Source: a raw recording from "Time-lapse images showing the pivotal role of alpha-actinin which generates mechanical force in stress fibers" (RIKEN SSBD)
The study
The authors express an shRNA against all four isoforms of the actin crosslinker alpha-actinin, or a non-targeting shRNA, in mouse C2C12 myoblasts. The collection holds confocal time-lapse of stress fibers, FRAP of GFP-actin, and 4-hour phase-contrast migration movies on fibronectin-coated glass or soft gel.

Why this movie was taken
It is one of several recordings of a single-cell migration assay, made to compare knockdown and control cells on different substrates. This one shows knockdown cells (not knockouts), seeded sparsely on a 2.3 kPa fibronectin-coated polyacrylamide gel and grown overnight. Single panel; grey is phase contrast, no fluorescence (Nikon BioStation IM, 37 C, 5% CO2). 25 frames, 10 min apart, 0 to 240 min; 0.441 µm per pixel, field 353 x 265 µm. No stimulus or drug is recorded. Seven focal planes 2 µm apart were recorded, and one is shown per frame; the chosen plane changes at frame 3 (20 min), so a step in focus or halo there is processing. Contrast is fixed, so bright halos can clip; there is no drift or background correction. Whole-field brightness changes and stationary blurred rings or shading are probably instrumental or optical (inferred).

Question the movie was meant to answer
How do alpha-actinin knockdown myoblasts move and change shape on a soft substrate over 4 hours?

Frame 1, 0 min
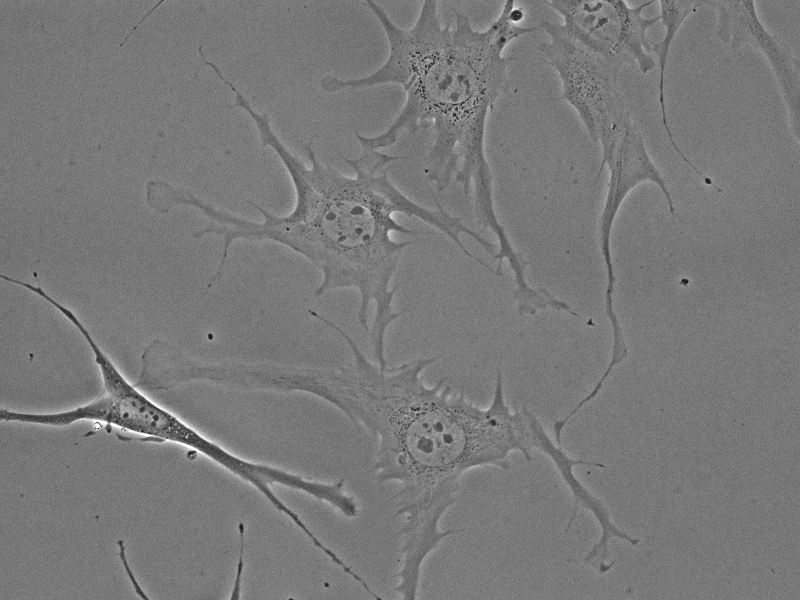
These mouse myoblasts crawl by coupling actin to the matrix: Arp2/3- and formin-driven polymerization pushes the front, integrins grip fibronectin, and myosin II pulls on stress fibers to advance the body and release the rear. Alpha-actinin normally crosslinks actin into those bundles and links them to adhesions, so tension can build and be shared across the cell. Here all four isoforms are targeted by shRNA, on a 2.3 kPa gel that would itself support little tension. The movie asks whether such cells can still coordinate protrusion and retraction, though it has no control cell and shows neither actin nor knockdown level.

At the start, the cells are well attached but not clearly polarized. The central cells are thin and spread, and each sends several long arms in different directions, with concave, spiky margins between them that suggest membrane held at discrete adhesions. Some arms end in broad, faint lamellae, others in thin tapers, probably tails that failed to retract. The neighbour at lower left is a narrow, thicker spindle with a strong halo, forked at both ends, so spreading varies between cells. Intact nuclei with prominent nucleoli, and granules gathered around them, argue against gross cell damage. Direction of travel cannot be judged yet.

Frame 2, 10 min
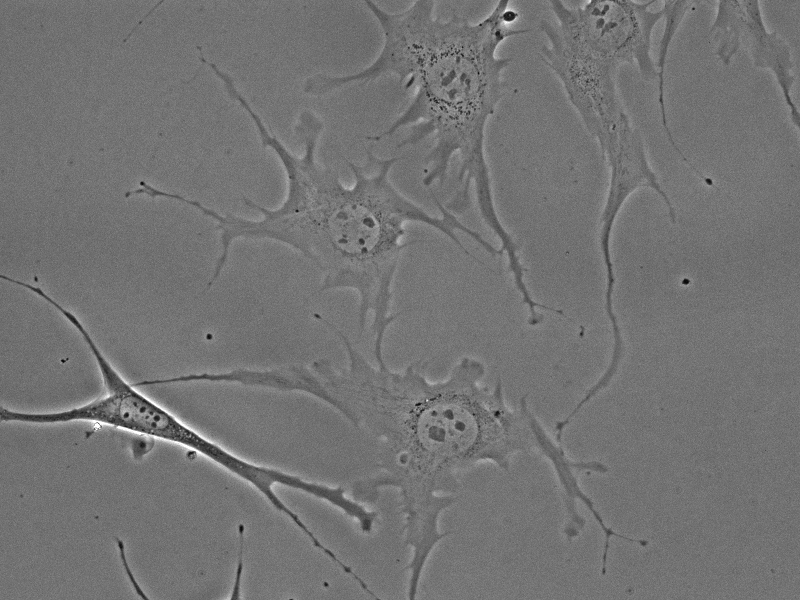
Protrusion and collapse are already occurring side by side within single cells. The lower central cell loses the broad lamella at the end of its long left arm, leaving a thin taper that still reaches about as far. The sheet probably lost actin support or side adhesions and was drawn inward, while the tip stayed gripped. The cell above it and the long arm of the topmost cell also lose broad tips, so some tapers are recently collapsed lamellae, not only the unretracted tails I suggested earlier.

New lobes appear along the flanks: the lower cell spreads a rounded lamella over its formerly scalloped upper edge, and its neighbour puts one out from the side of its upper arm. This suggests that local actin assembly remains vigorous despite the knockdown. The lower nucleus moves roughly 8 µm toward the new lobe, so traction may be shifting that way, but one interval does not establish sustained migration.

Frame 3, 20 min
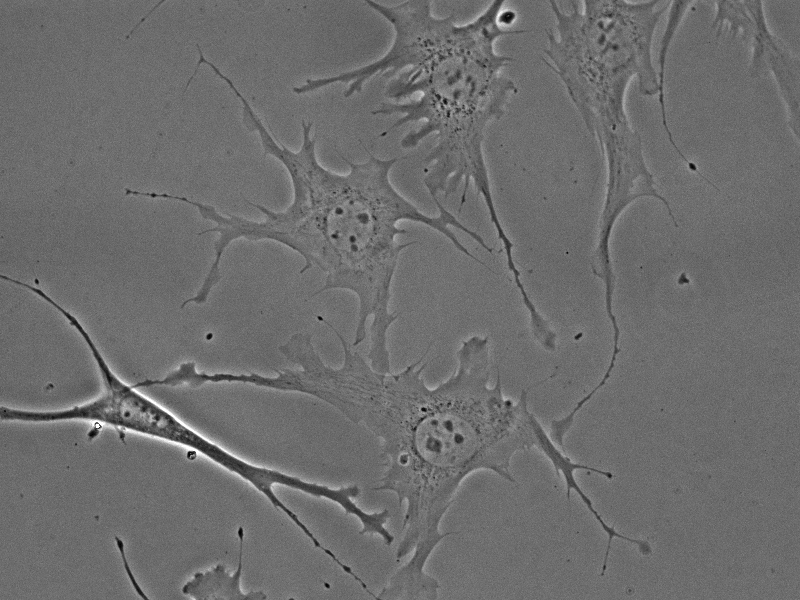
Thin arms now rebuild lamellae as well as lose them, so a collapsed taper is not necessarily a committed rear. The lower central cell regrows a small sheet near the far end of the left arm it had just lost. The topmost cell respreads the tip of its long lower arm, which reaches about 13 µm further. Retained tip adhesions probably keep these arms in place while Arp2/3-driven actin assembly restarts there.

The lower cell also pushes its upper lobe out by about 10 µm and spreads a second lobe beside its left arm, while the flank sheets of its right arm shrink into spiky branches. Yet its nucleus slips back about 4 µm from the new lobe. This weakens my suggestion that traction was shifting that way: protrusion and body movement look poorly coupled, perhaps because opposing arms still pull. The topmost cell's flank splits into several finger-like lobes, another sign of competing fronts. The sharper texture partly reflects the focal-plane change, so fine striations are not evidence of new stress fibers.

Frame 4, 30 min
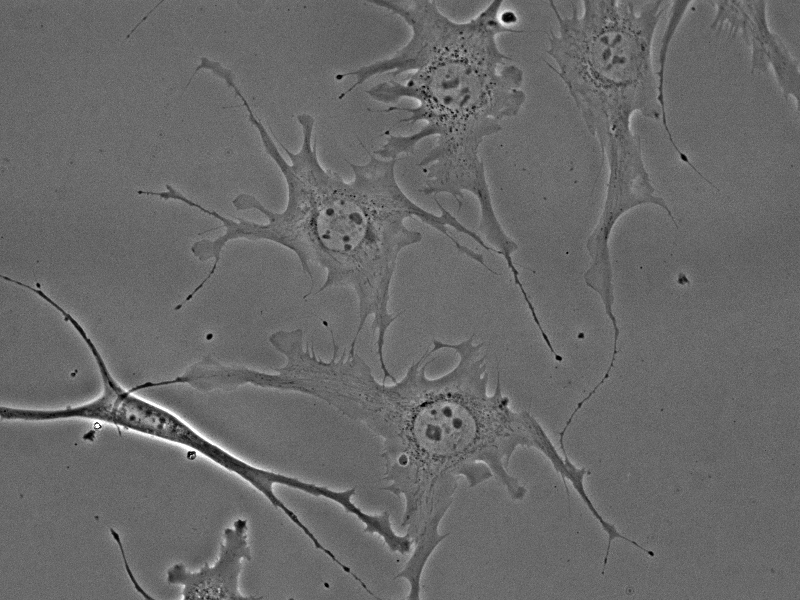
The knockdown cells now use old arms as tracks for new lamellae. The cell at the bottom edge fills in a broad lobe along a thread it already held out, and sheets broaden along the middle of the lower central cell's left arm and near the base of the topmost cell's long arm. Retained adhesions probably give renewed actin assembly a ready foothold, though membrane or cytoplasm spreading outward from the body could also contribute.

Other arms fail meanwhile. The topmost cell pulls its left arm in by about 20 µm and again loses the spread tip of its long arm, whose end holds. The cell between them thins its lower arms to tapers while pushing out rounded side lobes, so contractility is not abolished, even on this soft gel.

The lower cell's upper lobe spreads sideways around a cell-free window, and its nucleus moves back up about 5 µm. Its earlier slip therefore looks like rocking between competing fronts, not a reversal of travel.

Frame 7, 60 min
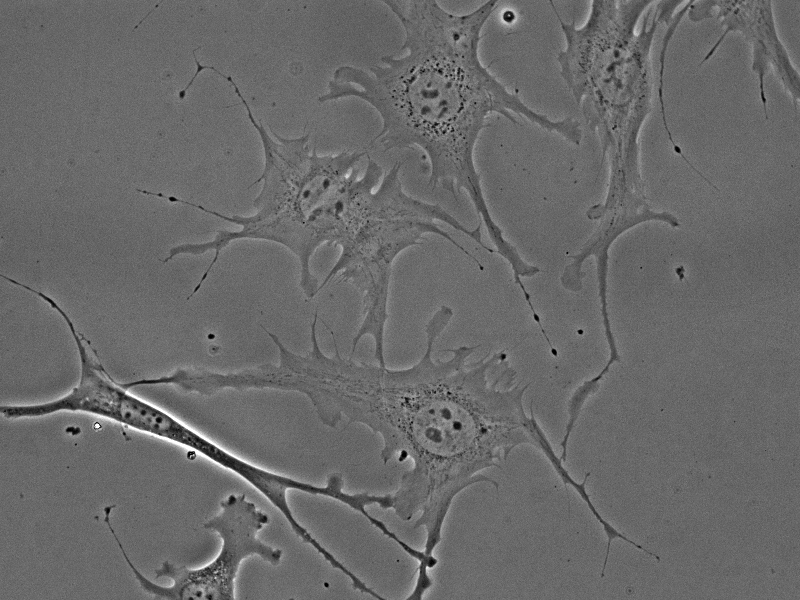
The knockdown cells now move lamellae along their arms rather than only making and losing them in place. In the right-hand cell, a spread patch travels outward along the long thread, about 50 µm in 30 min, leaving a thinner arm behind it. This strengthens the idea that some tip sheets arrive from the body, probably as actin-rich waves carrying membrane and cytoplasm. The lower central cell's left tip respreads by 50 min and collapses again by 60 min.

One front does persist: the topmost cell extends a flank lobe by roughly 30 µm into a broad arm. Yet its nucleus shifts about 10 µm the other way. In the cell beside it, the nucleus moves some 15 µm and elongates while the main arms stay out, so internal or tethering forces probably squeeze and pull it. The lower cell's nucleus stays nearly still despite its changing lobes. Coupling is not lost everywhere: the bottom cell's nucleus enters view behind its advancing front.

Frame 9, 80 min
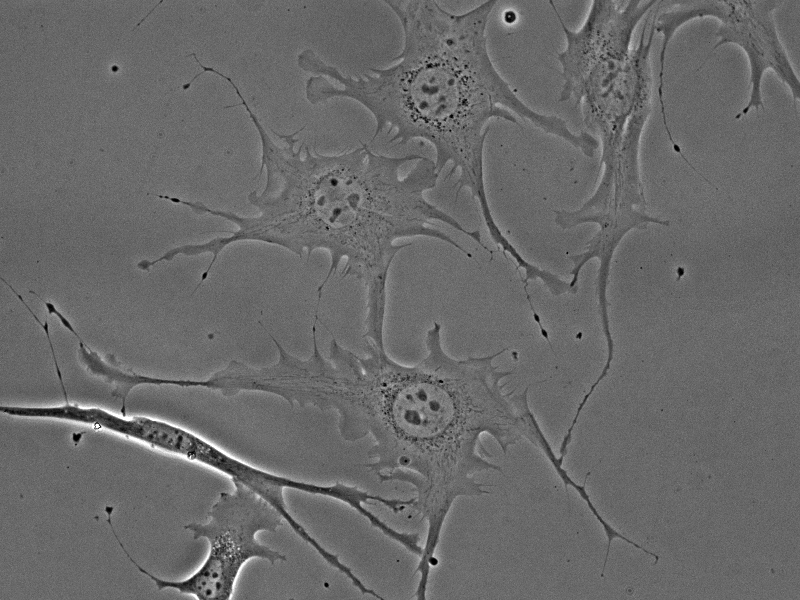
The spindle-shaped cell loses one of its opposing anchors, and its body straightens into line with the rest. The broad base of its upper-left arm narrows, then between 70 and 80 min empties into a thin beaded thread while the nucleus shifts about 11 µm the opposite way. Such a fast recoil suggests stored tension, probably myosin II-driven, so these knockdown cells can still carry some tension on soft gel.

The lower cell's adjacent left arm spreads a new lamella some 20 µm into the vacated space, although thread ownership is ambiguous where the cells touch. Its nucleus moves about 11 µm up and left over 20 min, its largest shift so far. Protrusion and body movement may be coupling here, but this is only about twice its earlier rocking and one excursion does not make it travel.

The bottom cell also advances with its nucleus until its front meets the spindle. Elsewhere fronts stay transient: the right-hand cell's travelling patch collapses into a beaded thread by 70 min. The middle cell's nucleus rounds up again, so its earlier squeeze was reversible.

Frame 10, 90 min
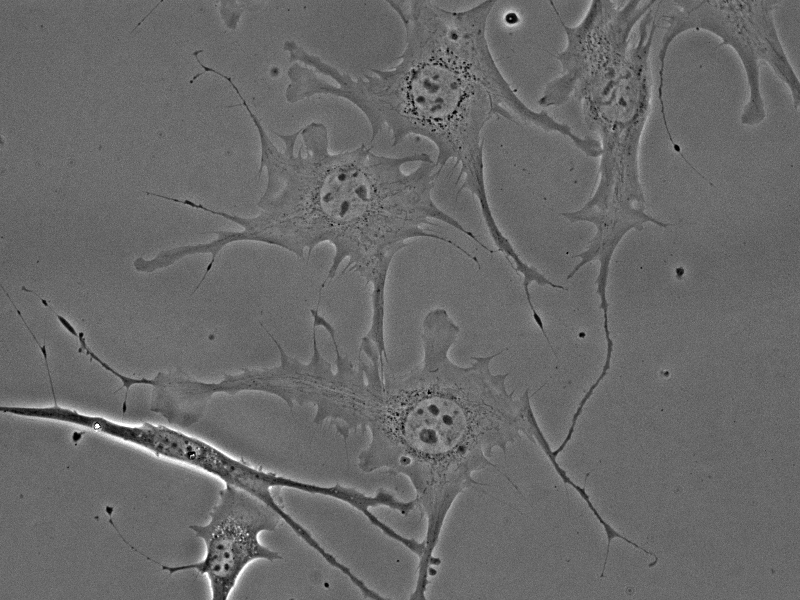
The bottom cell now brings its body up behind a stalled front. Its nucleus moves about 12 µm toward the spindle while its leading sheet stays at the contact and narrows, and its left tail thread keeps its far anchor. Touching the spindle may have checked protrusion while contractility kept pulling the rear in, so this knockdown cell can still couple the two steps.

The lower cell does not sustain its shift. Its nucleus moves about 8 µm back, away from the left arm, so the 80 min excursion belongs with its rocking. Along that arm the far lamella collapses into a beaded thread, while the sheet nearer the body spreads about 25 µm outward over the thin segment and fans toward the spindle. Supply from the body is therefore likelier here than regrowth at the tip, though local actin assembly probably drives the edge. Its upper spike also broadens into a rounded lobe, another competing front.

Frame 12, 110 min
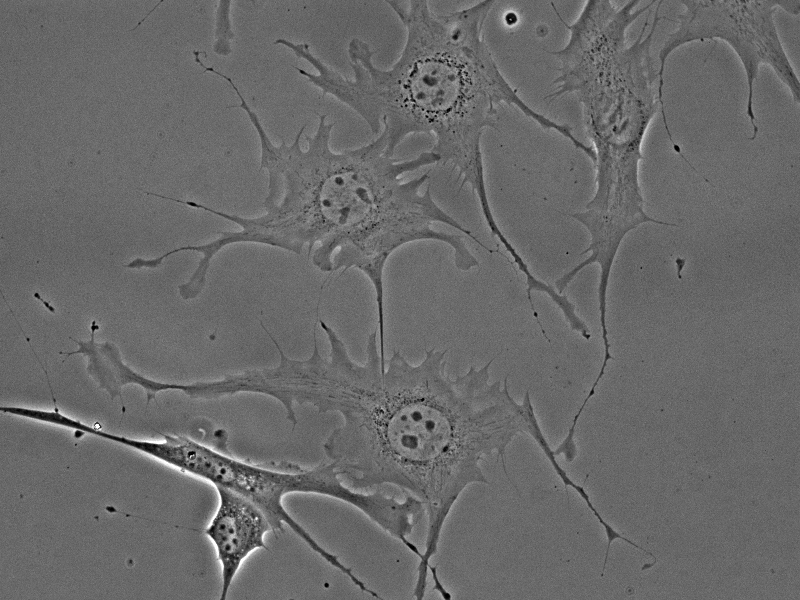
The spindle cell now moves its body into its leading arm. Its nucleus advances roughly 20 µm past the same surface particle while the rear narrows, and by 110 min a sheet fills most of the fork at the end of its upper forward arm, turning it into one broad arm; its lower, longer process stays thin and separate. Rear contraction probably drives cytoplasm forward as actin assembly fills the front, so this knockdown cell couples protrusion to translocation.

The bottom cell keeps closing on it. Its nucleus gains about 8 µm, the thick base of its left tail withdraws to leave a thin thread, and its body compacts with a brighter halo, so it has probably thickened against its neighbour.

In the lower cell, the left-arm sheet travels nearly 40 µm outward while the arm behind it narrows, strengthening the case for supply from the body. The beaded thread beyond is reduced to an isolated remnant, perhaps torn off. That cell's upper lobe collapses into spikes, and its nucleus shifts about 8 µm toward the spindle, which is still within its earlier rocking.

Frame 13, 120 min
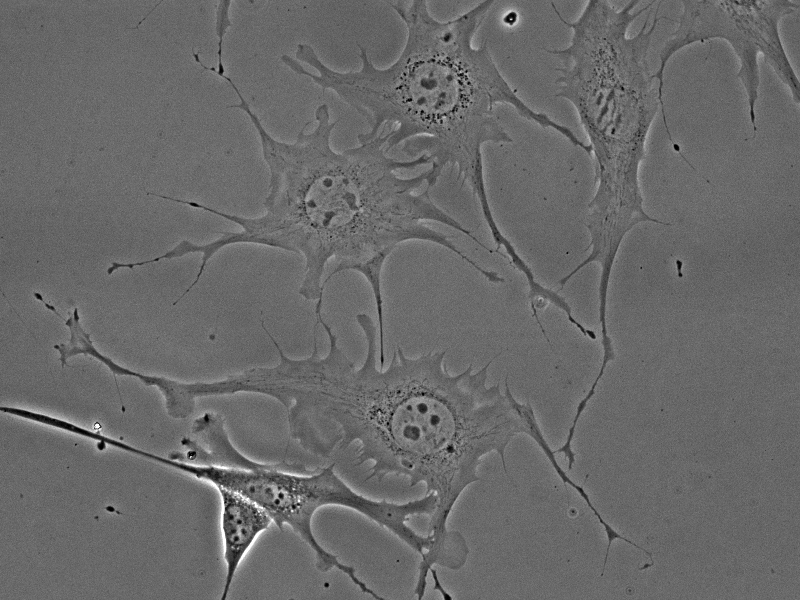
The spindle cell completes its rear contraction in one fast step. Its nucleus advances about 30 µm into the leading arm, the former body region empties to a thin tail, and a surface particle that lay over the cell is now outside it. Stored tension, probably from myosin II, likely released as rear side adhesions gave way, so these knockdown cells can still translocate quickly on soft gel. Ahead, its broad arm splits into two prongs against the lower cell.

A thin sheet with ragged, dark tips spreads about 20 µm beyond the spindle's trailing flank. The bottom cell is pressed against or beneath the spindle here, so this front could belong to either cell.

The bottom cell loses its left tail: the thread is no longer visible and its distal knot stays behind, suggesting breakage rather than clean detachment. The body's left corner smooths out, and its nucleus gains only about 6 µm.

In the lower cell, the left-arm sheet shrivels on reaching the tip and a new lobe emerges closer in, as if supply comes in pulses. Another lamella fans toward the spindle, yet the nucleus moves only about 4 µm.

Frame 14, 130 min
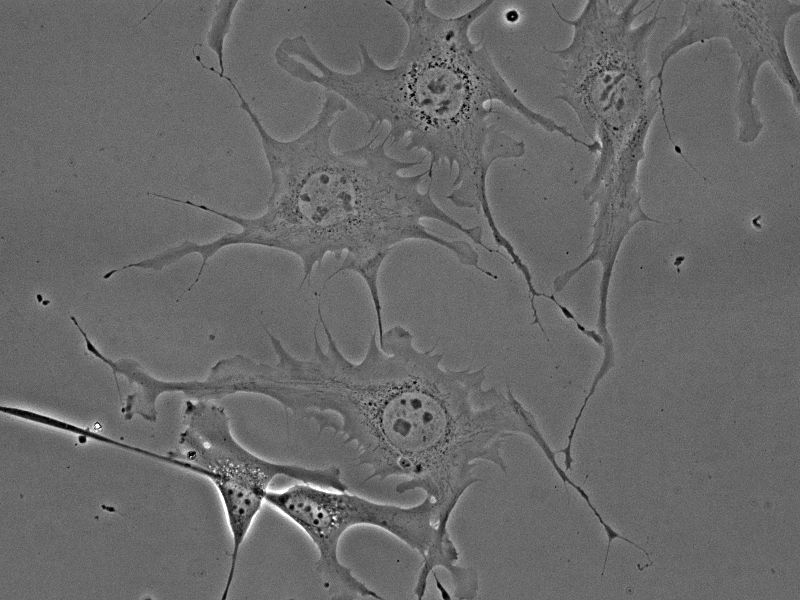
The spindle cell pulls its body clear of its neighbour and keeps travelling: its nucleus moves another 17 µm or so into the leading arm, and its rear shrinks to a point at the contact. Rear contraction, probably myosin II-driven, thus continues beyond the single fast step at 120 min. The long left thread runs into the bottom cell on the same line as the spindle's rear point on the other side, so the old tail probably passes under or over that cell and still tethers the spindle.

The bottom cell expands into the vacated space. Its granule-rich cytoplasm is now continuous with the broadened upper sheet, so the front that was ambiguous at 120 min is probably this cell's. A second blunt front extends along the spindle, and the nucleus moves about 12 µm upward.

In the lower cell, the lamella facing the spindle withdraws into a scalloped edge while sheets spread over its upper flank and along the left arm. Its nucleus shifts only about 4 µm, so its competing fronts still yield little travel.

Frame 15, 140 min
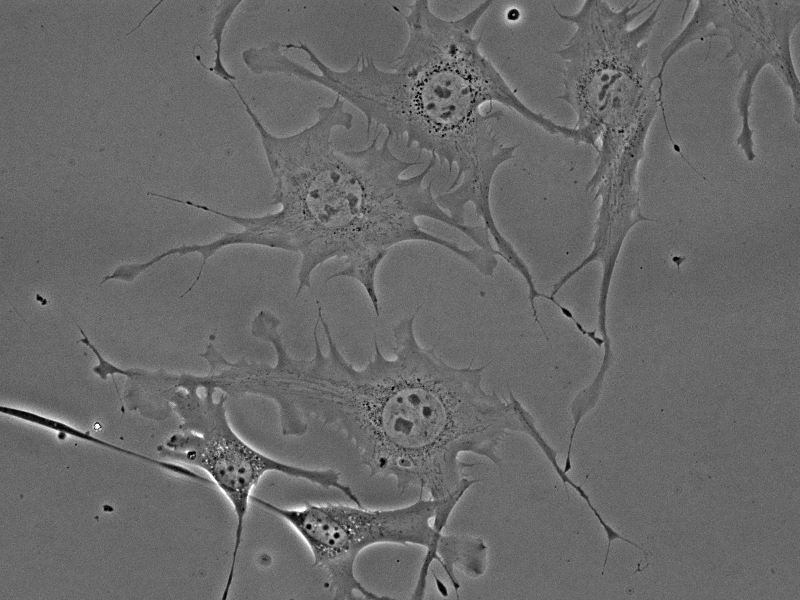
The two compact cells now move apart, each still bringing its body along. The bottom cell's nucleus rises about 13 µm toward the lower cell's left arm, its upper sheet reaches that arm, and its lower end draws out into a narrow tail. Its blunt front along the spindle collapses to a taper. The spindle's nucleus moves about 11 µm further away, and the contact opens to show a thread running from its rear, in line with the long left thread on the bottom cell's other side. The spindle is therefore still tethered to its old rear, and contraction probably draws the body forward faster than that tail can let go.

The spread cells again turn protrusion into little travel. The lower cell puts out club-shaped lobes from both sides of its left arm, yet its nucleus barely moves. Sheets also travel outward, about 15 µm along the middle cell's left arm and 20 µm down the right-hand cell's thread, supporting a recurrent supply from the body. The middle cell's lower arm lets go of the lower cell and shortens by about 12 µm.

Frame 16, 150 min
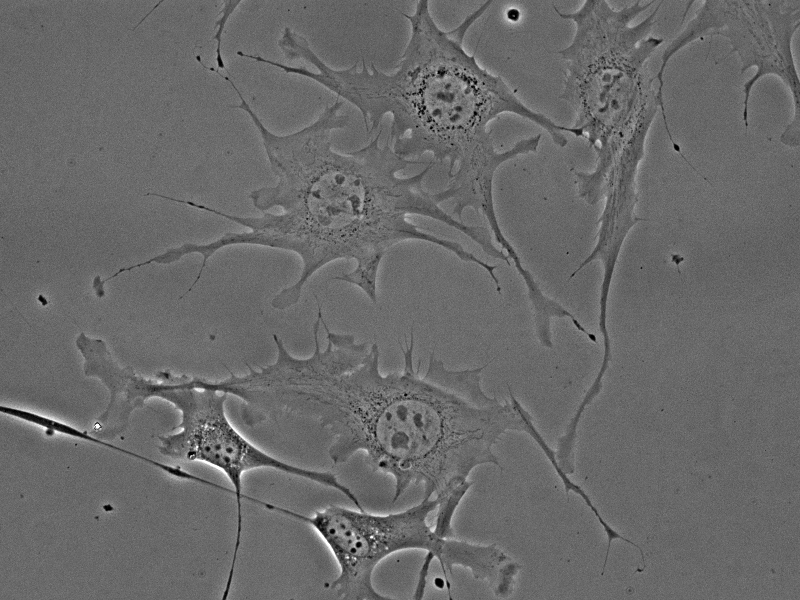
The spindle cell keeps moving while still tied to its old rear. The long left thread now runs past the bottom cell in full view, beads and all, straight into the spindle's rear corner. The spindle's nucleus advances about 10 µm, its rear taper empties into this thread, and its front lobe reaches about 15 µm further. Forward traction and rear contraction thus outpace tail release.

The bottom cell's nucleus moves about 11 µm up toward the lower cell, and its left-hand sheet withdraws.

Along the thin arms, the supply from the body continues: patches travel about 25 µm to the end of the right-hand cell's thread and fan out near the end of the topmost cell's lower arm. A broad lamella appears at the lower cell's left tip, though its club-shaped lobes collapse and its nucleus moves only about 4 µm; where the bottom cell overlaps this arm, ownership of the sheet is not certain. These fronts probably remain too brief or opposed to carry the body.

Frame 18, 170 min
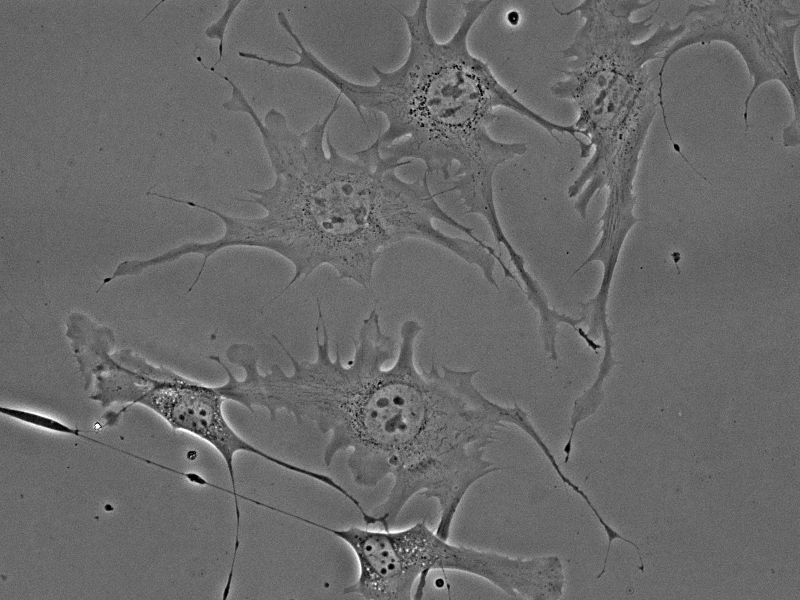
The two compact cells still turn protrusion into travel, pulling against tails they have not released. The spindle's nucleus advances about 17 µm and its front about 20 µm, while the rear thread thins and one of its beads slides some 10 µm toward the body. Rear contraction probably reclaims cytoplasm along the thread faster than its far anchor can let go. The bottom cell's nucleus moves about 20 µm, faster after 160 min. Its body leaves a surface particle behind and stretches along the lower cell's left arm, perhaps using that neighbour as a guide. Two thin trailing arms stay out.

The lower cell again only rocks: its nucleus shifts about 9 µm left by 160 min, then returns about half of that. Its left tip crumples into ragged remnants and its arm narrows to a dark cable where the bottom cell lies along it. A fan then appears at the tip, though that fan could belong to the bottom cell.

Along the right-hand cell's thread, the tip fan collapses to a dark knot, and another patch travels about 25 µm outward in 10 min, supporting repeated pulses rather than a stable front.

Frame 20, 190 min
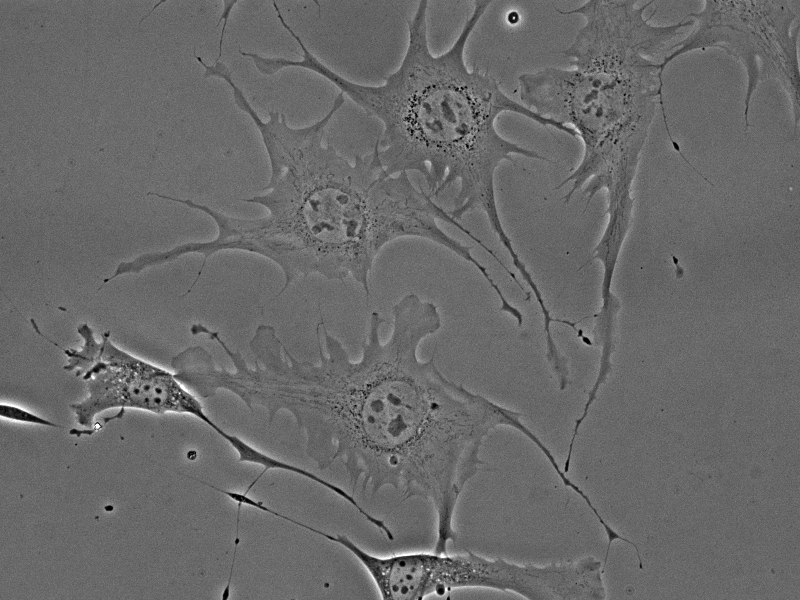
The spindle cell frees itself by breaking its tail rather than releasing the far anchor. By 180 min a gap divides the long thread, leaving the distal piece behind. The cell-side piece is drawn in, with its bead moving about 22 µm by 190 min. The nucleus advances only about 15 µm over both intervals, without a jump, so the thinned thread was probably no longer a strong restraint, while front traction and rear contraction kept the body moving.

The bottom cell travels about 24 µm into the area of the disputed fan. Its granules now lie there, favouring this cell as the fan's owner. The dark cable along its upper side, probably the lower cell's left arm, is still continuous with that cell at 180 min and gone by 190 min, leaving dark scraps and a thread at its old tip. The lower cell has thus probably lost its longest arm to collapse, and some of the bottom cell's ragged tips may be its remains. The bottom cell's two tails stay out and their fork is pulled away from the body.

The lower cell's nucleus barely moves, although its upper club spreads into a fan and a neighbouring lobe collapses to a stalk. The right-hand cell's patch reaches the thread tip and collapses as another appears upstream, again suggesting pulsed supply.

